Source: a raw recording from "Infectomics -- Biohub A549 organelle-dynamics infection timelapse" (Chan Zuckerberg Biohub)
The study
Live A549 human lung adenocarcinoma cells carrying fluorescent reporters were filmed on Mantis, a combined label-free and light-sheet fluorescence microscope. With this marker, 81 fields were filmed in each of three wells: uninfected (B2), dengue virus at MOI 5 (B3) and Zika virus at MOI 5 (B4). Seeding density is given as 200,000 cells.

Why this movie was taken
It is one dengue field (well B3) from a systematic collection, not chosen for what it shows. Left: fluorescence, green = CAAX-mScarlet (plasma membrane), magenta = H2B-IFP (nucleus). Right: label-free phase of the same field, one plane. There are 11 frames, 120 min apart, from 5 to 25 h after infection (taking the archive's 'hours post perturbation' as the first frame); 0.260 µm per pixel. Fluorescence is a projection that may not span the cells' whole depth, shown at gamma 0.7 with fixed contrast; the brightest parts can saturate. Bleaching, drift and focus are uncorrected. No channel reports which cells are infected. Fields of one well may overlap, so they are not independent replicates.

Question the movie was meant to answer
How, if at all, do cell shape, plasma membrane, nuclei and cell number change over this period in a dengue-exposed well, and does this differ from uninfected wells?

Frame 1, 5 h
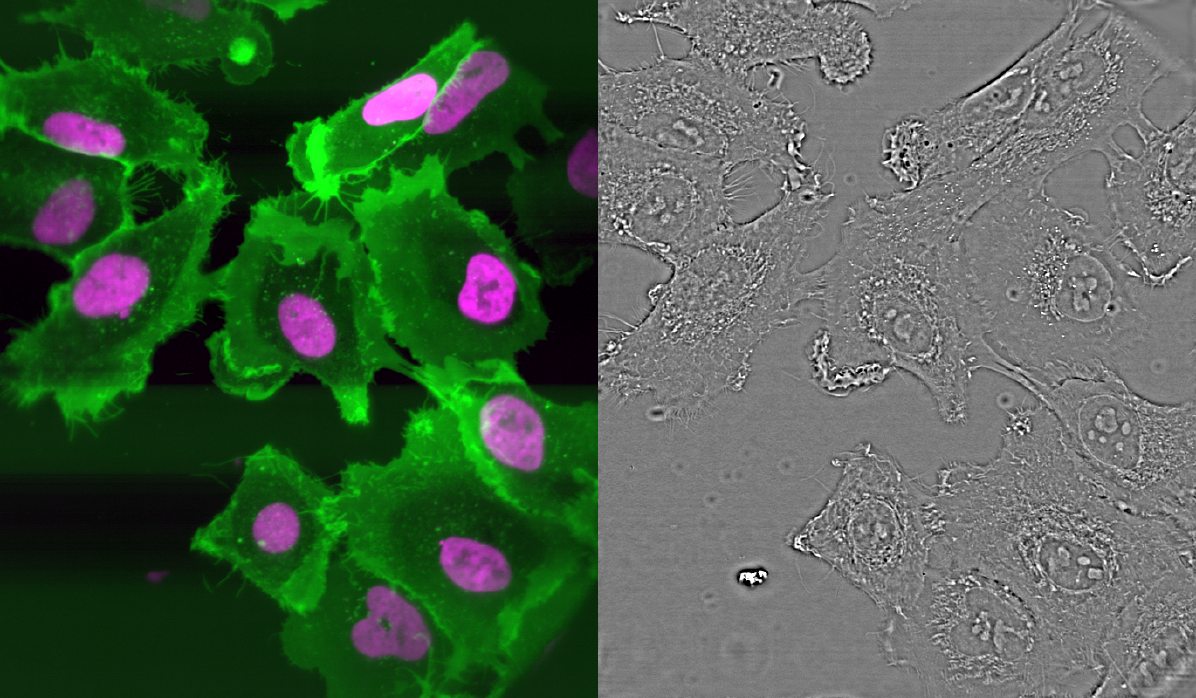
These A549 lung adenocarcinoma cells are attached, well spread and in interphase, with no overt damage 5 h into dengue exposure. They form a loose, subconfluent epithelial sheet with gaps, into which actin-driven protrusions can extend. CAAX-mScarlet, a lipid-anchored reporter on the inner face of the plasma membrane, outlines broad lamellae, folded ruffles and fine filopodia or retraction fibres, especially along free edges. Its small internal puncta are probably endocytic or recycling vesicles. H2B-IFP marks chromatin in about a dozen mostly smooth, oval nuclei, none with mitotic chromosomes. One is notched and another carries a small bud, irregularities common in this aneuploid cancer line and not evidence of infection. Phase shows prominent nucleoli and granular organelles crowded around the nuclei.

From other work, dengue enters by endocytosis, fuses from acidified endosomes, and translates and copies its RNA on remodelled ER; new virions usually appear after roughly half a day. By 5 h, infected cells would probably be in early translation and replication, which neither reporter detects. MOI 5 predicts that most cells met virus, but cannot identify which are infected. The movie asks whether spreading, membrane, nuclei or cell number later change; attributing any change to dengue needs the uninfected fields.

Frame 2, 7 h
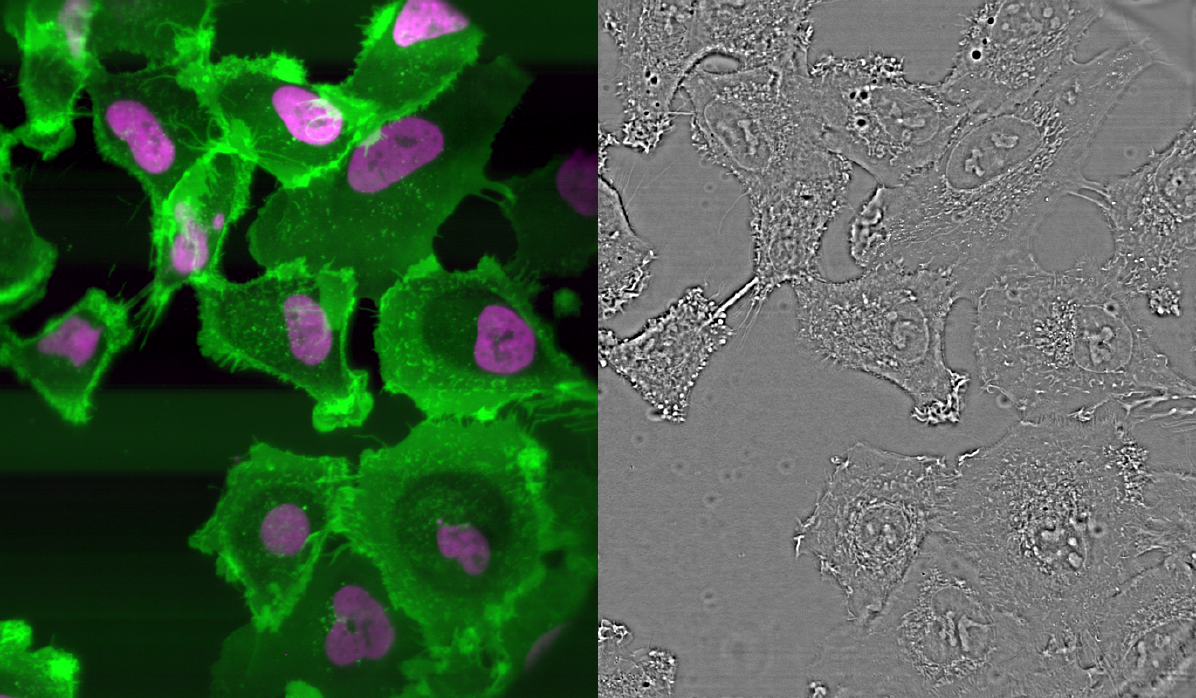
One A549 cell of the upper-left group has divided since 5 h, and its chromosomes have not fully separated. Two compact cells with small nuclei and no clear nucleoli now lie near where a single large nucleus, probably the budded one, was. A thin H2B-IFP thread about 18 µm long joins the two nuclei, running inside a straight, thick intercellular bridge that phase also shows. This is a chromatin bridge in daughters still finishing cytokinesis, probably from fused, entangled or under-replicated chromosomes. The inner, narrow daughter also carries a small, separate H2B-positive body, probably a micronucleus. In other human cells such bridges usually survive mitosis and last for hours into interphase (PMC7347108).

Around them, cells remodel their edges by actin-driven protrusion and contraction. The central cell keeps its nucleus nearly in place while it loses its broad upper lamella and side lobe and ruffles at its lower tip; a neighbour spreads a thin lamella into the space above. The large lower cell has rounded its outline, its nucleus looks smaller and indented, and CAAX-mScarlet puncta cluster beside it, perhaps in a recycling compartment near the centrosome.

I see no lysis. Segregation errors are common in aneuploid cancer lines and do not by themselves indicate dengue.

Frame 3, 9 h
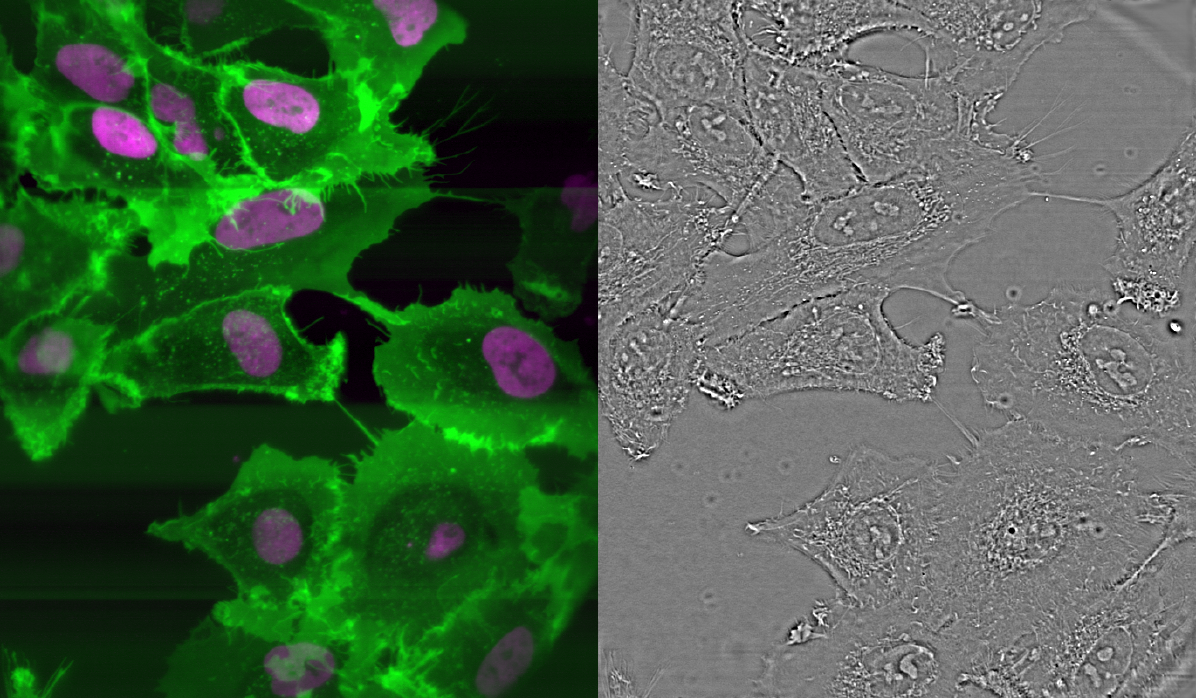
The A549 cells are closing ranks: the upper-left group, loosened at 7 h, has spread back into a nearly continuous patch. CAAX-mScarlet now forms bright seams where neighbours meet, fitting renewed cell–cell adhesion, though some overlap is possible and no junction protein is labelled. The large, thin cell has carried its nucleus about 36 µm toward the central cell and filled much of the space that had opened, giving up its far lamella. The central cell has elongated toward its neighbour on the open side, its nucleus following by about 15 µm, and leaves a retraction fibre to the large lower cell. Actin-driven spreading and rear contraction probably explain both.

The narrow daughter has flattened, exposing a two-lobed nucleus, or two abutting nuclei; the small H2B-positive body persists beside it, supporting a micronucleus. Phase shows a straight rod still running between this cell and its sister. The H2B thread cannot be traced in it at the sampled depth, so the chromatin bridge may persist unseen.

The large lower cell's H2B-IFP area has shrunk again, but the cell stays spread and phase still shows nucleoli over a wider region, so incomplete depth sampling is as likely as condensation. I see no rounded mitotic cell or death, and nothing specific to dengue.

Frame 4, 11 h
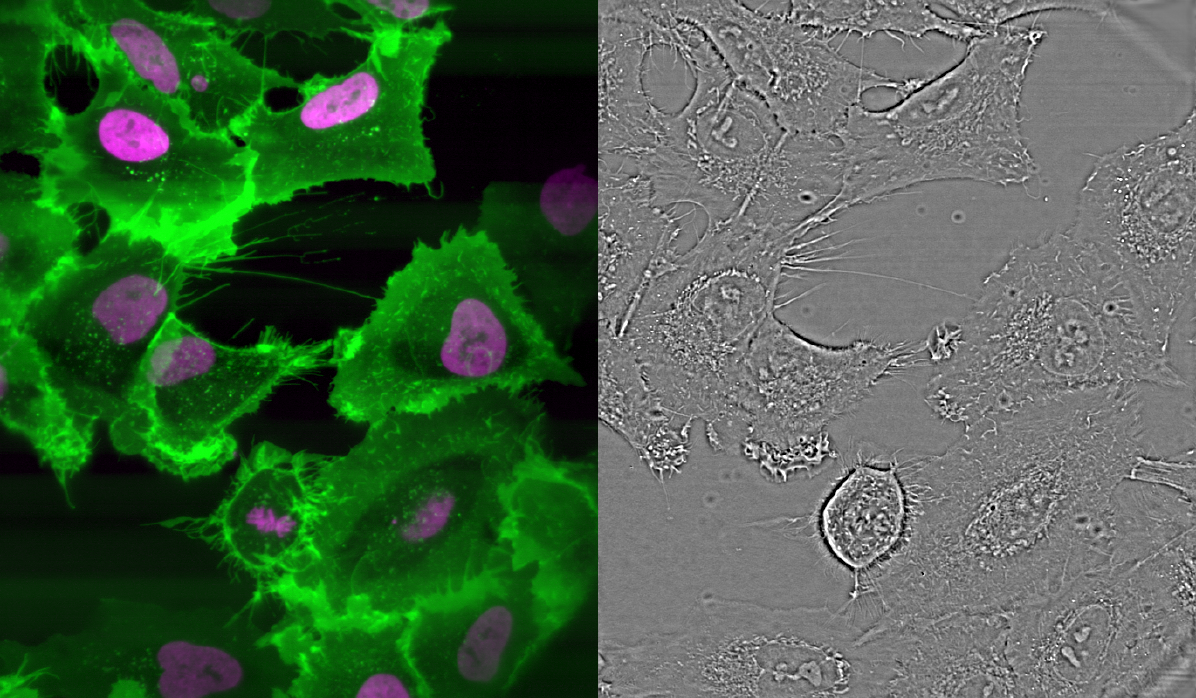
Another A549 cell has entered mitosis, the first caught rounded in this field. The angular cell beside the large lower cell was in interphase at 9 h; it has now rounded, and its H2B-IFP has condensed into a compact, irregular bar, fitting prometaphase or metaphase. Mitotic cortical tension probably drives the rounding, while retraction fibres keep it anchored. Lack of obvious blebbing or fragmented chromatin argues against apoptosis. It shows that this cell can still enter mitosis, not whether it is infected.

The large, thin cell has kept travelling the same way, its nucleus moving about 43 µm further to lie beside the central cell's, so its rear lamella has left the gap it had filled. Long, branched CAAX-mScarlet fibres stretch back across that gap and mark its former adhesions. The central cell moved in the same direction, ruffling at its lower edge, while its neighbour across the gap spread upward. So the closing of ranks at 9 h was temporary.

The large lower cell remains spread with nucleoli, further weakening condensation as the explanation for its small H2B area.

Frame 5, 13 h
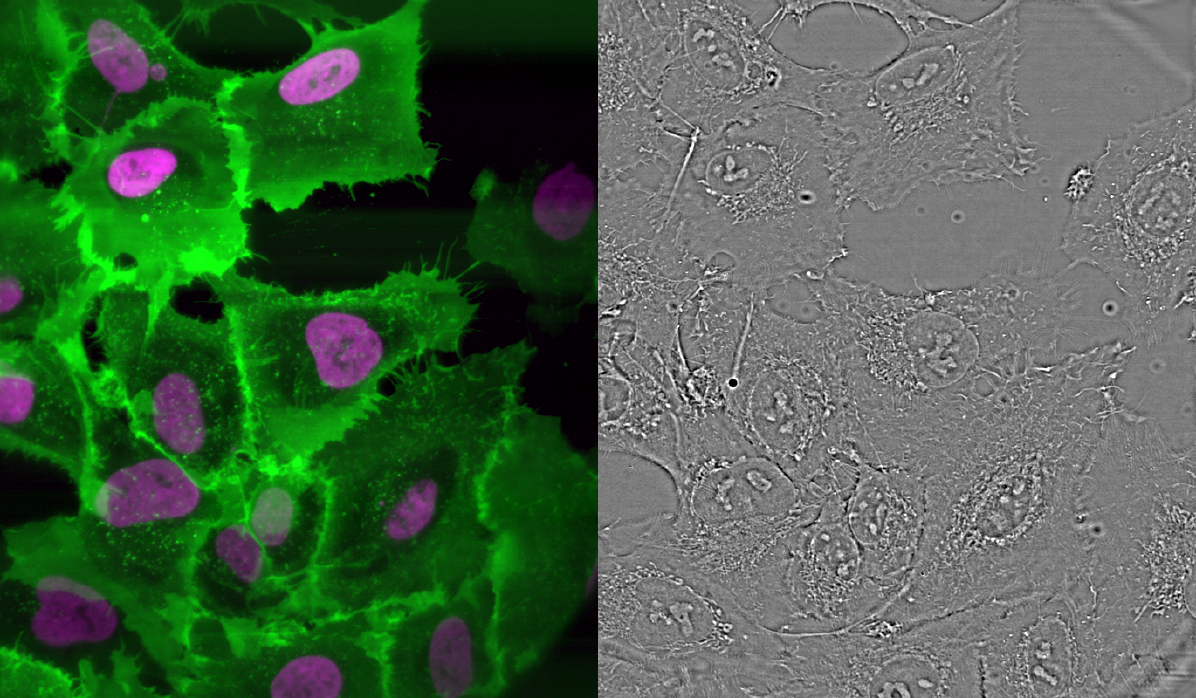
The mitotic A549 cell has divided. Two small, adjacent nuclei now occupy its former place, separated by a CAAX-mScarlet seam. Phase shows nucleoli in both, so the daughters have rebuilt interphase nuclei, resumed nucleolar assembly and re-spread within 2 h. This confirms mitosis rather than apoptosis at 11 h and adds one cell, with segregation apparently even at this resolution. The upper daughter's nucleus looks pale because membrane signal overlaps it, not because its chromatin clearly differs.

Meanwhile, the neighbour across the gap has crossed it, carrying its nucleus about 34 µm and meeting the central pair along a bright seam, probably through actin-driven migration slowed by contact. The pair moved down toward the daughters; which cell leads is uncertain. Their long retraction fibres have largely gone, and the open space has moved upward rather than simply closed.

The micronucleus-like body persists, and the nucleus beside it now shows a thin H2B-IFP tail pointing toward its sister along a straight rod in phase. That fits a chromatin bridge still under tension. I see no death or rounding; division and motility at 13 h argue against widespread injury, but do not exclude infection.

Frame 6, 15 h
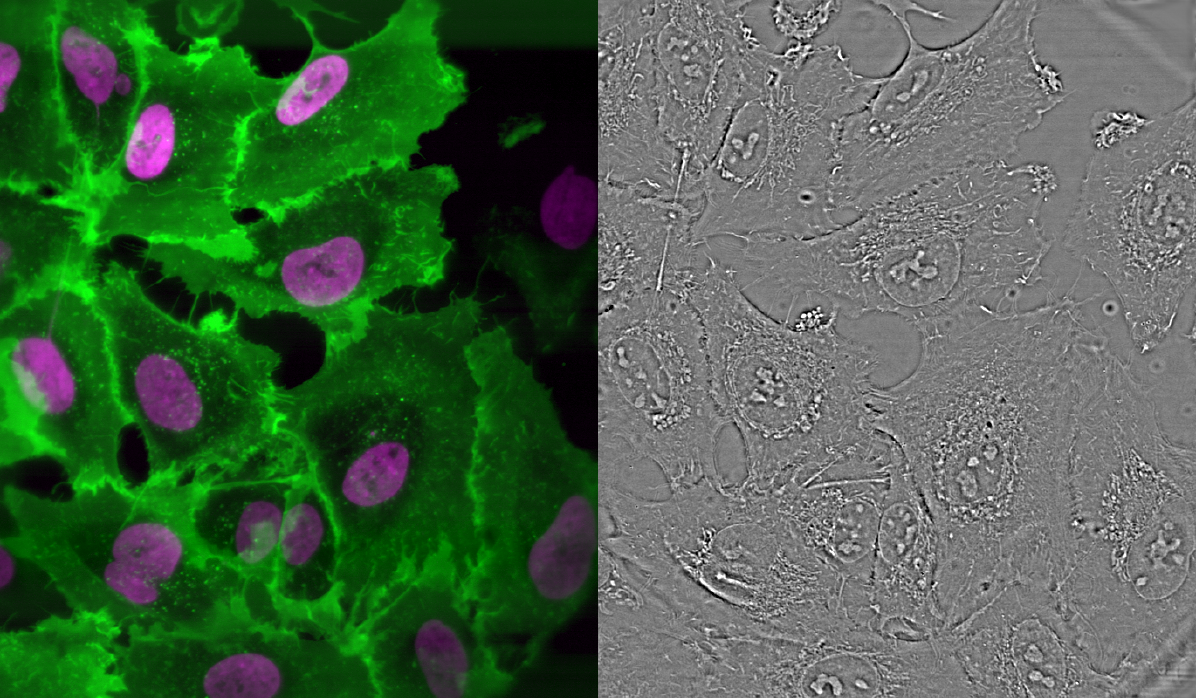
The A549 sheet has exchanged neighbours without losing motility. The cell that met the central pair at 13 h has turned aside, carrying its nucleus about 20 µm up into the open space, nearly at right angles to its earlier path. It now forms a bright CAAX-mScarlet seam with the upper cells, while its old contact has parted into a gap spanned by retraction fibres. Protrusion toward free space, with contraction and adhesion release behind, probably drove this.

The daughters of the 11 h mitosis remain side by side, with nucleoli in both. The large lower cell's H2B-IFP area has widened again, which favours incomplete depth sampling over condensation as the cause of its earlier shrinkage.

The older pair is still tied together. H2B-positive tails reach out from both sister nuclei toward each other along a taut rod in phase, with the micronucleus-like body beside the upper one; only the middle is too faint to follow. So the chromatin bridge from the early division has probably lasted about 8 h, within the range seen in other human cells (PMC7347108).

A compact, granular cell at the top edge is too cropped to call mitotic or dying. Nothing here is specific to dengue, even at an age when new virions could be appearing.

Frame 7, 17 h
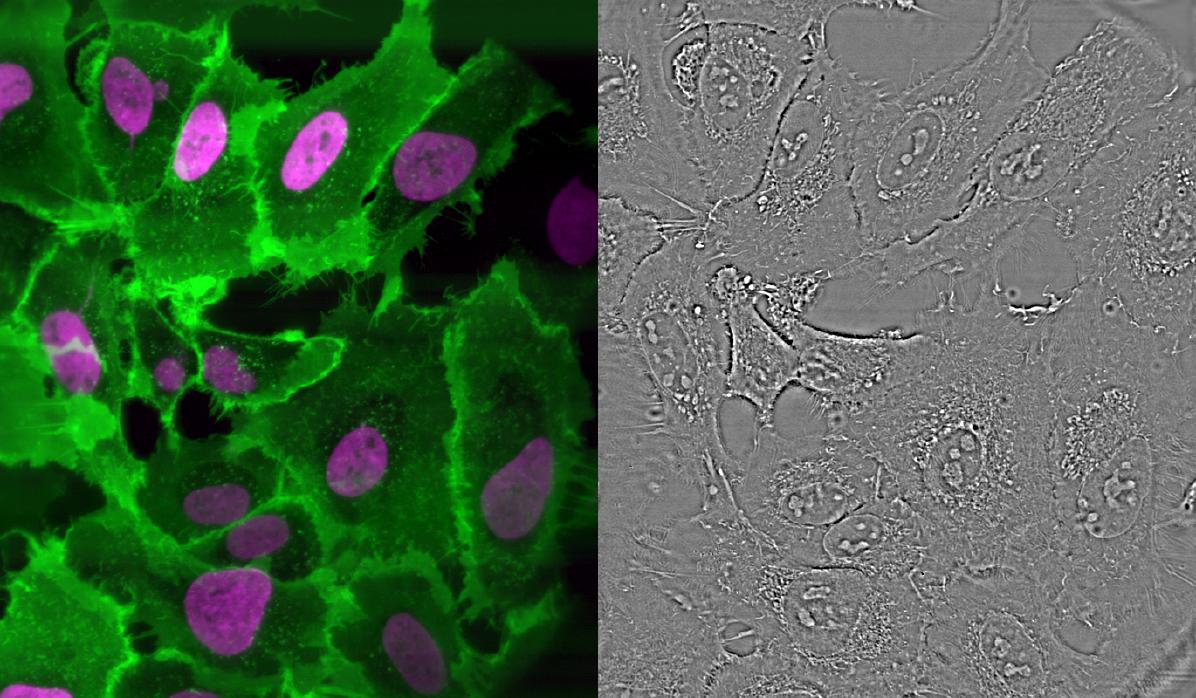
A third A549 cell has divided, entirely between frames. At 15 h the central cell on the gap's left had one interphase nucleus; now two smaller nuclei lie there, separated by a CAAX-mScarlet seam. Phase shows no clear nucleoli in either, unlike the 13 h daughters, so mitotic exit was probably more recent. One daughter has spread a lamella, arguing against nuclear fragmentation in a dying cell. The other's nucleus looks markedly smaller, with a faint H2B-positive patch beside it: perhaps uneven segregation, perhaps incomplete depth sampling.

The chromatin bridge of the earliest pair is now traceable end to end, an H2B-IFP thread some 45 µm long from the micronucleated cell's nucleus to its sister's. It has therefore survived about 10 h of interphase while both cells migrated, and it is thickest where it leaves the lower nucleus. The straight phase rod that enclosed it is no longer evident.

The restless cell from the gap has doubled back, carrying its nucleus roughly 40 µm past its bright-nucleus neighbour and leaving a membrane tail; that neighbour moved down to occupy part of the vacated space. Proliferation and migration therefore continue at 17 h, without revealing whether these particular cells are infected.

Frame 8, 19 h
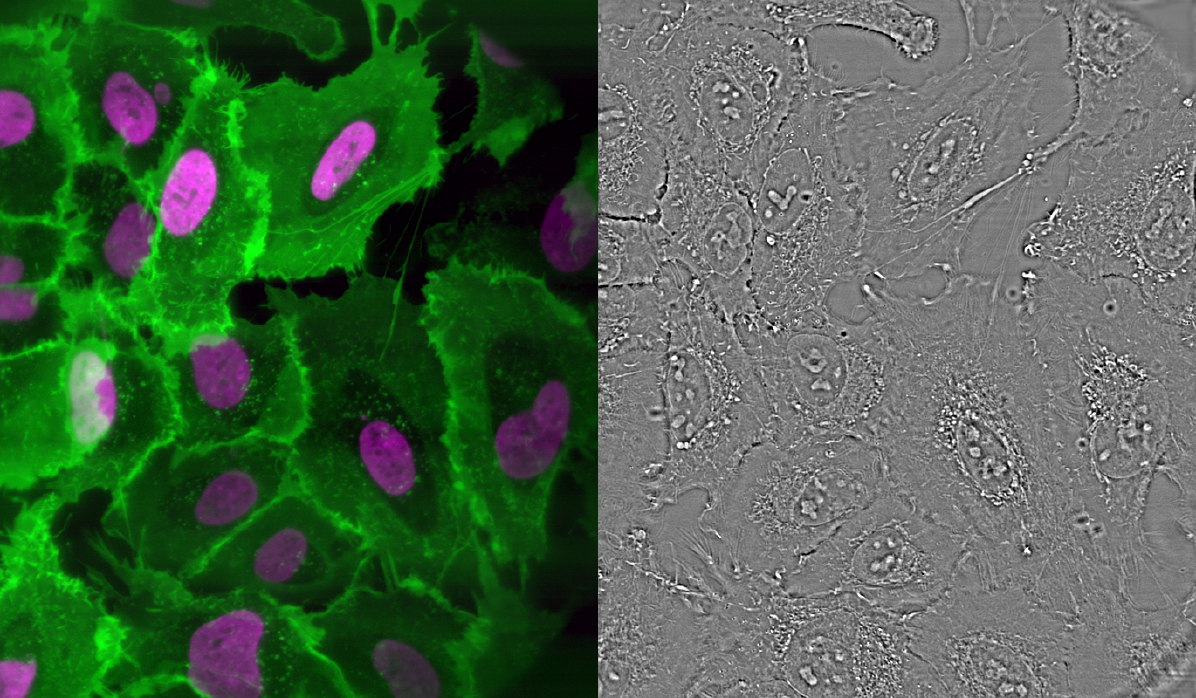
The chromatin bridge of the earliest pair has probably broken, after lasting at least 10 h. The micronucleated cell's nucleus keeps only a short H2B-IFP stub, its sister keeps a longer thread pointing toward it, and no thread can be followed between them, where another cell's nucleus now lies. In other human cells, actomyosin pulling is needed to snap such bridges (PMC7347108); continued migration probably supplied the tension here. Both sisters stay spread, with nucleoli, and the micronucleus-like body persists.

The latest daughters have rebuilt interphase nuclei, and the cells are closing ranks again. One daughter stayed in place; its nucleus has enlarged, phase now shows nucleoli, and its lamella has sealed the small holes below it. The other is probably the cell whose nucleus now lies about 36 µm above, among the upper cells. If so, its near-normal size makes uneven segregation less likely than recent mitotic exit or shallow sampling at 17 h.

The restless cell has probably gone to the top edge, trailing a long retraction fibre, while its bright-nucleus neighbour fans into the vacated space. Two small nuclei separated by a CAAX-mScarlet seam have appeared at the left edge, possibly new daughters that moved in. I see no death, and nothing specific to dengue.

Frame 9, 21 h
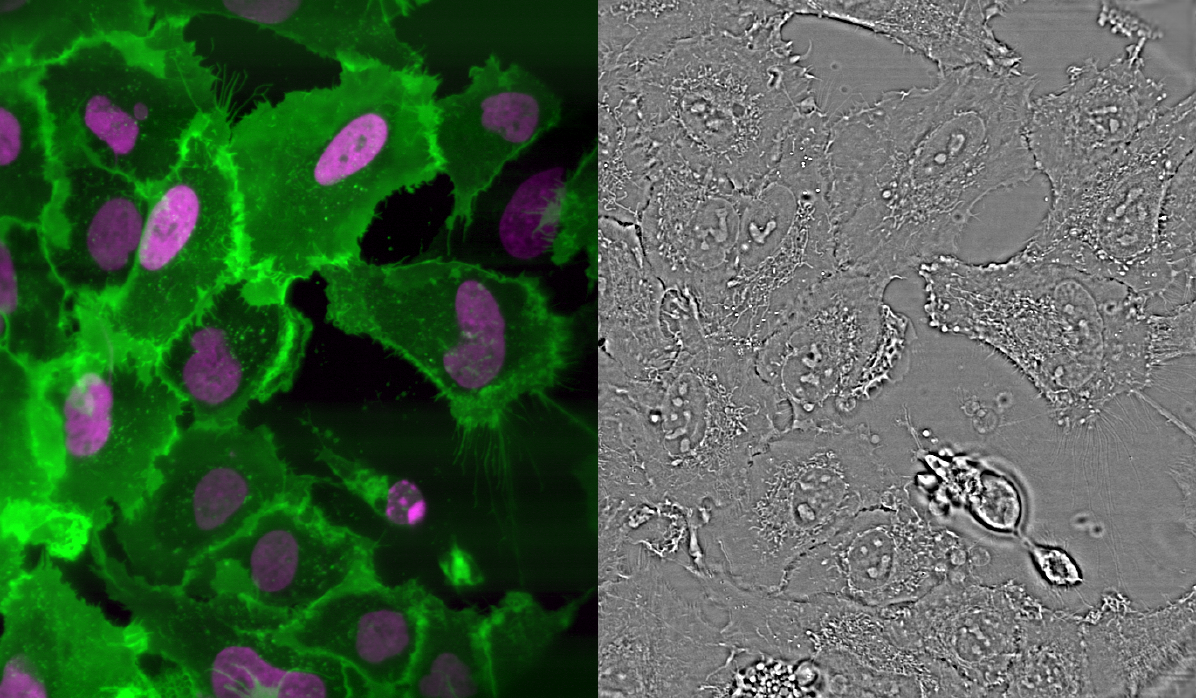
One A549 cell has died, the first whole-cell death seen clearly in this field, probably by apoptosis. It is the large lower cell followed since 5 h, which was spread, with nucleoli and a smooth nucleus, at 19 h. Its territory is now bare, and near its former nucleus lies a shrunken, blebbed, refractile body with H2B-IFP collapsed into a small sphere with dense clumps. A thread joins it to a CAAX-mScarlet-positive fragment without H2B, which argues against division. Caspase-driven contraction and chromatin condensation would explain this, but no caspase or membrane-integrity marker confirms it.

A second refractile bleb cluster has appeared at the bottom edge, without visible H2B-IFP. It may be a corpse from outside the field, lying over the cells.

The survivors respond to the opening: the central cell ruffles along its new free edge, its nucleus now lobed, while the right-hand neighbour has moved up and inward, its nucleus shifting nearly 30 µm and trailing retraction fibres. At the bottom edge, two nuclei replace one, either a division or an arrival from outside.

Dengue can kill A549 cells, but uninfected cultures also lose occasional cells, so one death cannot be assigned to infection.

